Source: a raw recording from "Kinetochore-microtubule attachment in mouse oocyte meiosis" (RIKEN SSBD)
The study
The authors examine how the stability of attachments between kinetochores and microtubules is regulated during meiosis I in mouse oocytes, looking at Aurora B/C kinases, the phosphatase PP2A and bivalent stretching.

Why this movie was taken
It is one of several recordings of oocytes expressing different PP2A regulatory subunits (PR72, B55 or B56) tagged in the same way, apparently to compare where they localise. Here the subunit is PR72 ("B2alpha" in the file name) fused to three mEGFPs (green); H2B-mCherry marks chromosomes (magenta). No drug or other treatment is stated. Left panel: confocal fluorescence, maximum projection of 17 planes 1.5 µm apart, so depth is lost. Right panel: transmitted light, middle plane only. Each field is about 30 µm wide, so only part of the oocyte is seen. 60 frames, about 15 min apart, from 0 to 887 min; the stage at time 0 is not recorded. Four frames are missing and black. Jumps of the whole field are probably the microscope re-centring on the chromosomes. Images are smoothed, gamma 0.8, with contrast fixed per channel for this movie alone, so a weak channel can show mostly background; bleaching is uncorrected.

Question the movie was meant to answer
Where is the PR72 fusion relative to the chromosomes, and does its distribution change over time?

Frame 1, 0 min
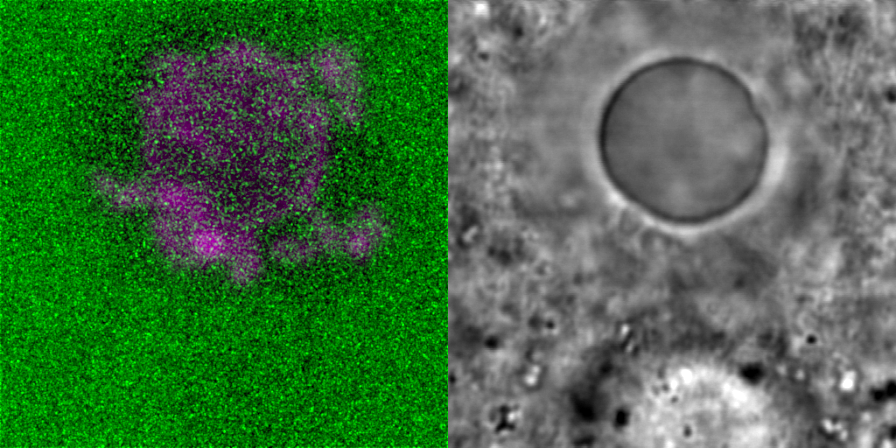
This is a mouse oocyte held in prophase I, with its nucleus, the germinal vesicle, still intact. A large, smooth nucleolus about 11 µm across sits in clear nucleoplasm, bordered by granular cytoplasm. H2B-mCherry shows chromatin wrapped around the nucleolus, with strands reaching outward and one bright clump at its edge, probably clustered pericentromeric heterochromatin. No separate condensed bivalents are visible. This resembles the nucleolus-surrounding arrangement that, in other work, marks fully grown oocytes competent to resume meiosis.

On resumption, Cdk1 activity normally drives nuclear envelope breakdown, the chromosomes condense into bivalents, and a spindle assembles without centrioles. Over several hours, kinetochores exchange unstable attachments for stable ones before homologues separate and a polar body is extruded. Aurora B/C phosphorylation destabilises attachments; PP2A opposes it, and its regulatory subunit helps decide where the phosphatase acts. In other studies, B56 brings PP2A to kinetochores and centromeres. The movie asks whether PR72 goes there too.

For now, the PR72-mEGFP signal is diffuse in the cytoplasm and weaker across the nuclear region, suggesting that the fusion is largely kept out of the nucleus. It shows no enrichment on chromatin, although the grainy signal could hide a small pool.

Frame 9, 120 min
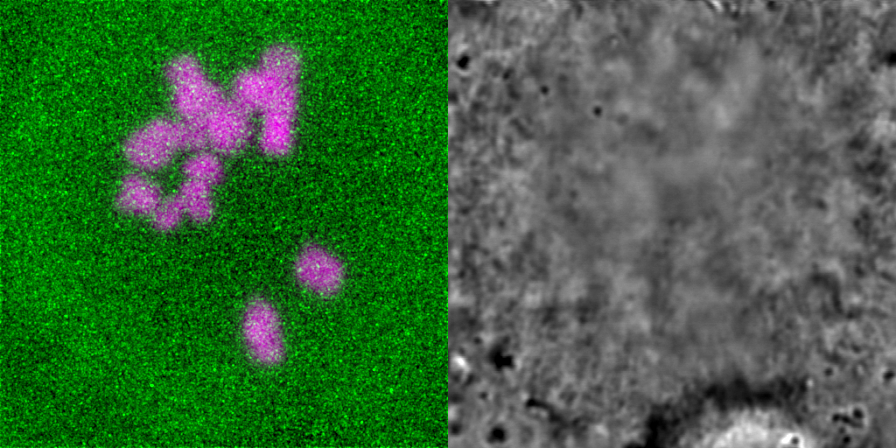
The oocyte has resumed meiosis: between 30 and 45 min its nuclear envelope broke down and the nucleolus disassembled, as Cdk1 activation would normally cause. The nucleolus and clear nucleoplasm are still there at 30 min; by 45 min they are gone and the chromatin has collapsed into a compact mass. That mass tightens by 60 min, then loosens from 75 min into stubby bodies, probably condensed bivalents, some still overlapping at 120 min. Condensation concentrates H2B-mCherry, although continued expression could add to its brightening. Growing microtubules probably help spread the chromosomes, but they are unlabelled. Two outlying bodies, perhaps bivalents from the peripheral chromatin strands, remain apart, so the chromosomes are not yet gathered on a common plate.

The PR72 fusion fills the former nuclear area once the envelope is lost, supporting its earlier exclusion. At 45 min only, it is slightly brightest just beside the chromatin mass, on the side facing the old nuclear interior. This is gone by 60 min, so it is a brief gathering next to the chromatin, perhaps with membranes closing in around it, rather than lasting binding. A slightly dimmer zone then lies among the chromosomes. PR72 forms no distinct kinetochore-like foci; its overlap with chromatin could be cytoplasmic signal projected from above and below.

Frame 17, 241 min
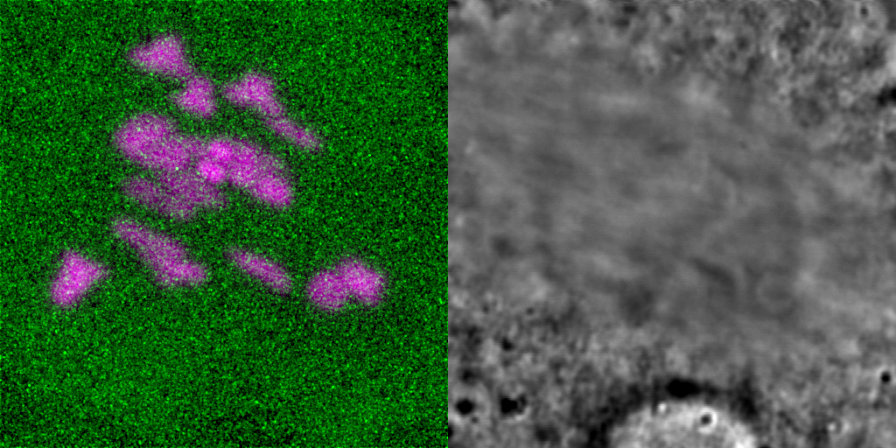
The oocyte's chromosomes go from dispersing to being pulled along a shared axis, which suggests that the spindle is becoming bipolar. Up to 195 min the cluster opens out into mostly separate, stubby bivalents, and the two outlying ones become part of a wider scatter. Between 195 and 226 min several bivalents lengthen, and by 241 min many are slender and nearly parallel, some roughly 5 to 8 µm long. Unlabelled spindle microtubules probably now pull homologous kinetochores toward opposite poles while chiasmata hold the homologues together. In support, the transmitted-light view shows a granule-poor zone with faint streaks along the same axis by 226 to 241 min. Tilting alone would be unlikely to align so many bivalents. They are stretched but still not gathered on a plate, so attachments are probably still being corrected.

PR72 remains diffuse, with no foci even on stretched bivalents. Its overall dimming could be bleaching or loss of the fusion.

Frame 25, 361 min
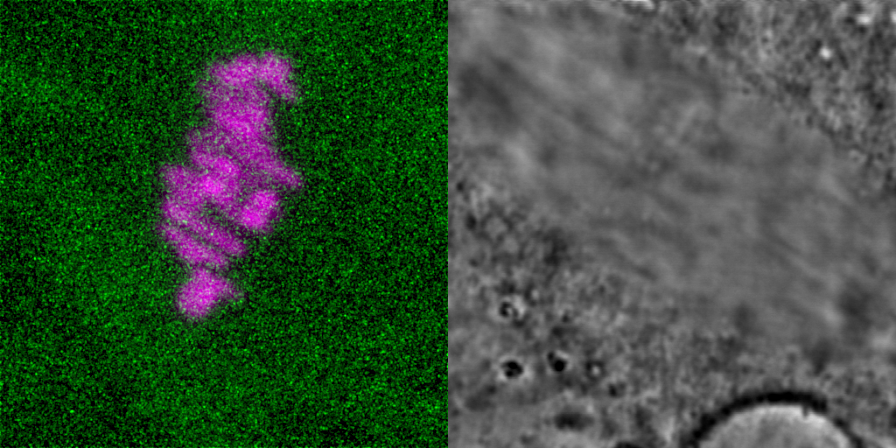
The oocyte's bivalents congress to the spindle equator, taking it from prometaphase toward metaphase I. Most of this happens early: at 256 min two bivalents still lie far to either side of the main group, toward the presumed poles, and by 286 min neither remains there. Gathering is then slower, as bivalents beyond the two ends of the band close in, leaving an uneven plate about 17 µm long by 361 min. Several bivalents stay slender and parallel, lying across the plate along the spindle axis. This fits homologues pulled toward opposite poles, with motors such as kinesins and changes in kinetochore microtubules probably driving alignment. In transmitted light, the streaked, granule-poor zone now forms a clearer oblique band, supporting a more ordered bipolar spindle. Alignment alone does not show that every attachment is correct, and no homologues have separated.

PR72 still shows no kinetochore-like foci or enrichment on aligned chromosomes. Its diffuse signal is slightly weaker around them, perhaps because the spindle and chromatin exclude cytoplasm.

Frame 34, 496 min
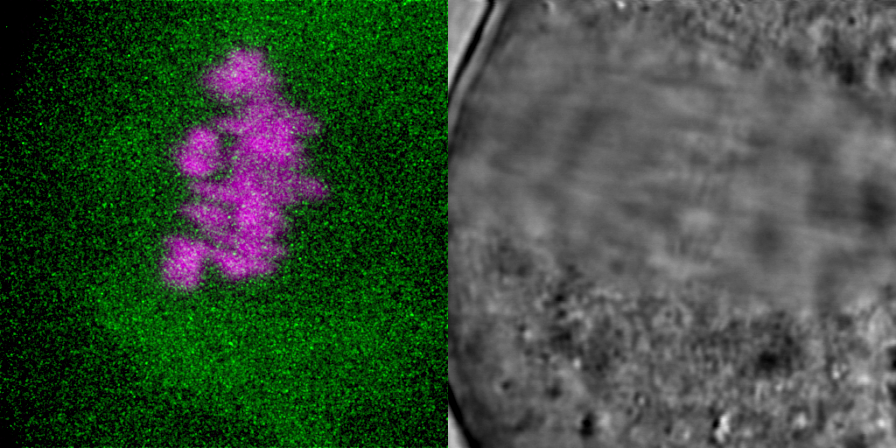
The oocyte brings its spindle close to the cortex while still in meiosis I, preparing for an asymmetric division. The cell edge is clear in the chromosome-centred field by 436 min, and by 496 min the plate lies about 16 µm from it, as the streaked spindle zone swings to point more directly at it. In other mouse oocytes, formin-2 nucleates actin around the spindle, pushing on surrounding mitochondria (PMC6959240); actin is unlabelled here.

Chromosome alignment is not yet settled. The plate loosens at 391 min, two bodies sit off it by 421 min, and it is compact again at 451 min. By 496 min two rounded bodies lie on its cortical side. They are probably bivalents that are less stretched or tilted, perhaps still correcting attachments. These excursions are not anaphase, since no two chromosome sets separate.

PR72 is no longer even through the cytoplasm. From 391 min it is strongest in a jacket of finely granular cytoplasm flanking the spindle, weaker in the spindle, and falls off sharply in the granular cytoplasm farther out. The jacket may be the endoplasmic reticulum and mitochondria that gather around the meiosis I spindle in other work, but no organelle is labelled. There are no kinetochore-like foci.

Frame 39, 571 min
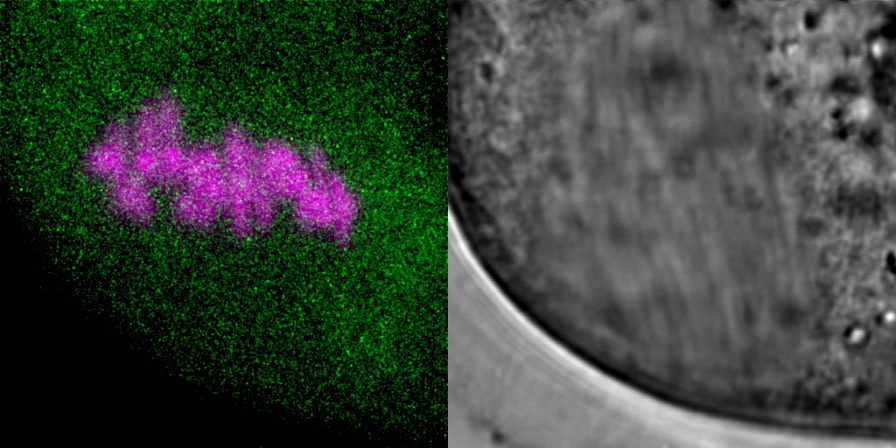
The oocyte regathers its straggling bivalents into a single metaphase I plate, so for now the earlier misalignment is reversed rather than carried into anaphase. The two rounded bivalents on the cortical side persist through 541 min, one resolving into two lobes lying roughly along the plate instead of across it; a third bivalent stands off the far end from 511 to 541 min. By 556 min the two-lobed one has merged with the band, while another bends off one end. By 571 min that end has come into line, leaving a nearly straight plate about 18 µm long with many bivalents stretched across it. Probably, unstable attachments were replaced by bipolar ones; no homologues have separated.

The spindle loses its best orientation for polar body formation. At 511 to 526 min it points almost straight at the nearest cortex, about 17° off. It then turns farther than the nearby cortex does, and by 571 min lies more than 50° off. Part of the turn could be the oocyte rolling. The plate stays about 16 µm from the cell edge until 556 min and is about 13 µm away at 571 min.

PR72 remains strongest in cytoplasm beside the spindle, with no kinetochore-like foci even on this ordered plate.

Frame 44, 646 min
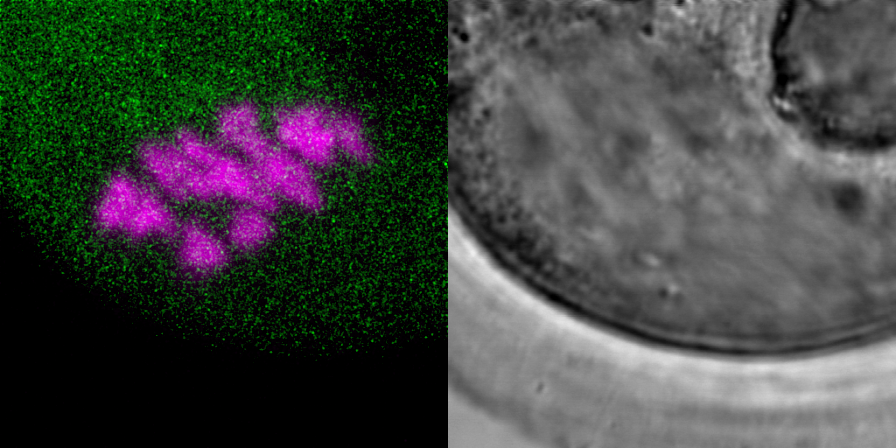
The oocyte fails to hold its straight metaphase I plate: bivalents come apart again but still do not separate as homologues. One drops out on the cortical side by 586 min, and by 601 to 616 min the plate opens into distinct bodies with gaps between them. By 646 min the main group has partly closed up, leaving two rounded bodies on the cortical side. Attachments are probably still turning over, although a spindle tilting in depth would also widen the projected plate.

The streaked spindle zone and plate swing further, mostly by 616 min, until the spindle lies nearly along the cortex, about 65 to 70° from pointing at it. The plate also comes closer to the cell edge, from about 13 to 11 µm. The spindle is therefore cortical but poorly oriented for pushing one set of homologues into a polar body.

The rounded, dark-rimmed body that lay beside the nucleus and early spindle, or one just like it, comes back into the field by 586 min, and more of it is in view by 646 min. It is therefore probably not a newly formed vacuole. PR72 is weak there, as expected for a body that excludes cytoplasm; a droplet left by injection is one guess. Elsewhere PR72 stays diffuse, strongest in cytoplasm away from the cortex, with no kinetochore-like foci.

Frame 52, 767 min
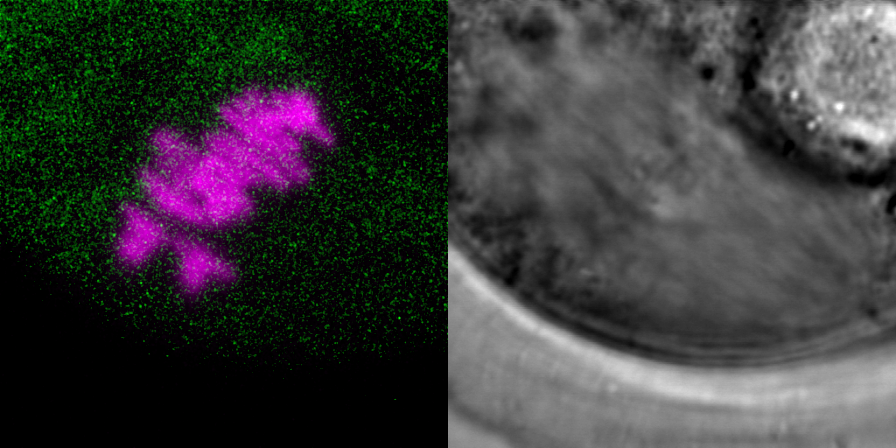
The oocyte remains in meiosis I about 12 h after envelope breakdown, still recovering stragglers rather than separating homologues. From 661 to 722 min, four rounded bodies lie on the cortical side of the plate. Two of them draw together into a bilobed body by 722 min and join the main group by 752 min; the other two stay off one end, and by 767 min one projects clearly toward the cortex. They may be poorly stretched bivalents or prematurely separated homologues, which H2B alone cannot distinguish.

By 752 min the main group is more compact and lies more squarely across the streaked spindle zone. The spindle itself keeps its place, 11 to 12 µm from the cell edge and lying nearly along it. In other mouse oocytes, anaphase I begins about 8.5 h after envelope breakdown (PMC6063951), and two other oocytes expressing this fusion, imaged alike, divided after about 7 to 8 h. The fusion and the imaging therefore do not always block division, though dose and light damage can differ between cells. Checkpoint signalling that restrains APC/C is a reasonable guess, but a few misaligned bivalents alone often fail to hold mouse oocytes in meiosis I (PMC3898714).

The PR72 fusion is dimmer, weaker around the chromosomes and spindle and without kinetochore-like foci even on the stragglers.

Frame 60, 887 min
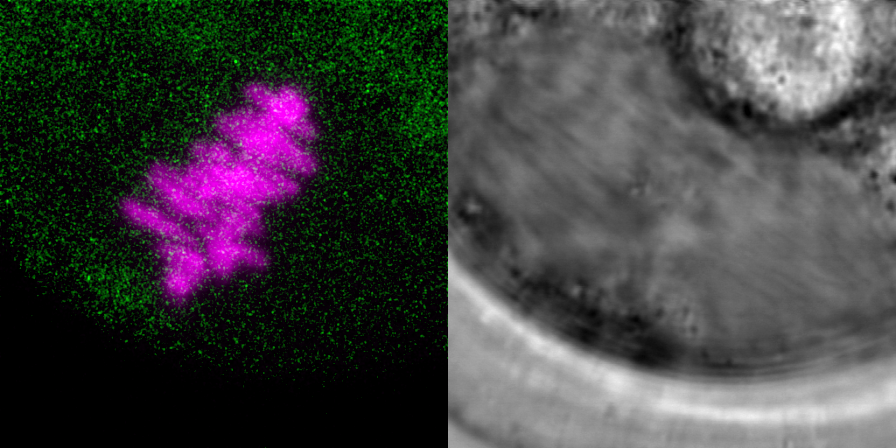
The oocyte draws its last stragglers back to the metaphase plate but ends the recording still in meiosis I, about 14 h after envelope breakdown. One of the two outlying bodies joins the main group by 812 min; the other stays apart until about 872 min and meets the end of the plate at 887 min. From 842 min several bivalents look slender, parallel to the spindle streaks and drawn out across the plate, one about 5 µm long. Their homologues are probably under opposing tension but still joined by chiasmata. The compact plate at 827 min opened again by 842 min, so the final alignment may also be temporary. The spindle still lies nearly along the cortex, 12 µm from it. The block persists even when most bivalents look stretched, so misalignment need not be the whole cause: an active checkpoint, DNA damage from imaging, which arrests mouse oocytes in meiosis I through the checkpoint (PMC5665484), or APC/C failure are all possible. No anaphase or polar body appears.

PR72 stays cytoplasmic to the end: it is stronger in granular cytoplasm outside the spindle, including a patch near the cortex from 857 min, without kinetochore-like foci. After early exclusion from the nucleus it never concentrates on the chromosomes, although weak or brief kinetochore binding could be missed.

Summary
On meiotic resumption, a mouse oocyte breaks down its nucleus, pairs a microtubule spindle with condensed bivalents, and normally separates homologues once attachments are stable. This oocyte began in prophase I, its chromatin around a large nucleolus. Envelope and nucleolus were lost between 30 and 45 min, and stubby, probable bivalents appeared from about 75 min. By 226 to 241 min many were stretched in parallel, which suggests spindle forces pulling on homologues still joined by chiasmata. They congressed to an uneven plate by 361 min. The spindle lay about 16 µm from the cortex by 496 min and pointed almost straight at it at 511 to 526 min, then turned until it lay nearly along it by about 600 min, and stayed so. A straight plate formed by 571 min but opened again at 601 to 616 min. Stragglers persisted on the cortical side from about 646 min until the last met the plate at 887 min. No anaphase or polar body appeared about 14 h after envelope breakdown; checkpoint signalling is a reasonable guess at the cause. Microtubules, attachments and checkpoint proteins were not labelled.

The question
The PR72 fusion is cytoplasmic and never concentrates on the chromosomes. At 0 min it is weaker in the nuclear region; after envelope breakdown it fills that region. At 45 min only, it is slightly brighter beside the condensing chromatin. It then stays diffuse around the bivalents, and from 391 min it is strongest in a jacket of granular cytoplasm flanking the spindle, weaker in the spindle and in cytoplasm farther out. No kinetochore-like foci appear at any stage. One B56 oocyte from the same study, judged the same way, shows clear chromosomal foci from about 4 h that strengthen later, so foci that bright would have been seen here. One B55 oocyte shows a jacket around the spindle like that of PR72, so the jacket is not special to PR72. The movie clearly shows the broad distribution and its change, but noise, projection and dimming could hide weak or brief binding, and there is no kinetochore marker.

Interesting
The plate repeatedly aligned and loosened without anaphase (571, 646, 842 min). Two of three other PR72 oocytes divided about 7 to 8 h after envelope breakdown and the third also failed to divide, so expression and imaging do not always block division. Continued attachment turnover under an active checkpoint, imaging damage or a high dose of the fusion could explain this cell. The lack of anaphase is certain; the cause is not. Controls expressing H2B-mCherry alone, Mps1 inhibition, DNA damage staining, and Mad2 and cold-stable microtubule staining would separate these.

The PR72 jacket around the spindle may follow the endoplasmic reticulum and mitochondria known to surround the meiosis I spindle (PMC6959240), or simply denser cytoplasm there. I am fairly sure of the pattern and unsure of its cause. Triple mEGFP alone, an organelle marker and single optical sections would test this.

The spindle turned from facing the cortex to lying nearly along it (526 to 600 min). Whether this follows from the failure to divide or comes from the same fault is unknown. Actin and tubulin labels would show what released it.

A rounded body lies near the nucleus or spindle from the start until about 466 min and again from 586 min, and the other injected oocytes have similar ones. If it is one object, a newly formed vacuole is unlikely; an oil droplet left by microinjection is possible. I am unsure of its identity. Lipid dye and uninjected oocytes would help.

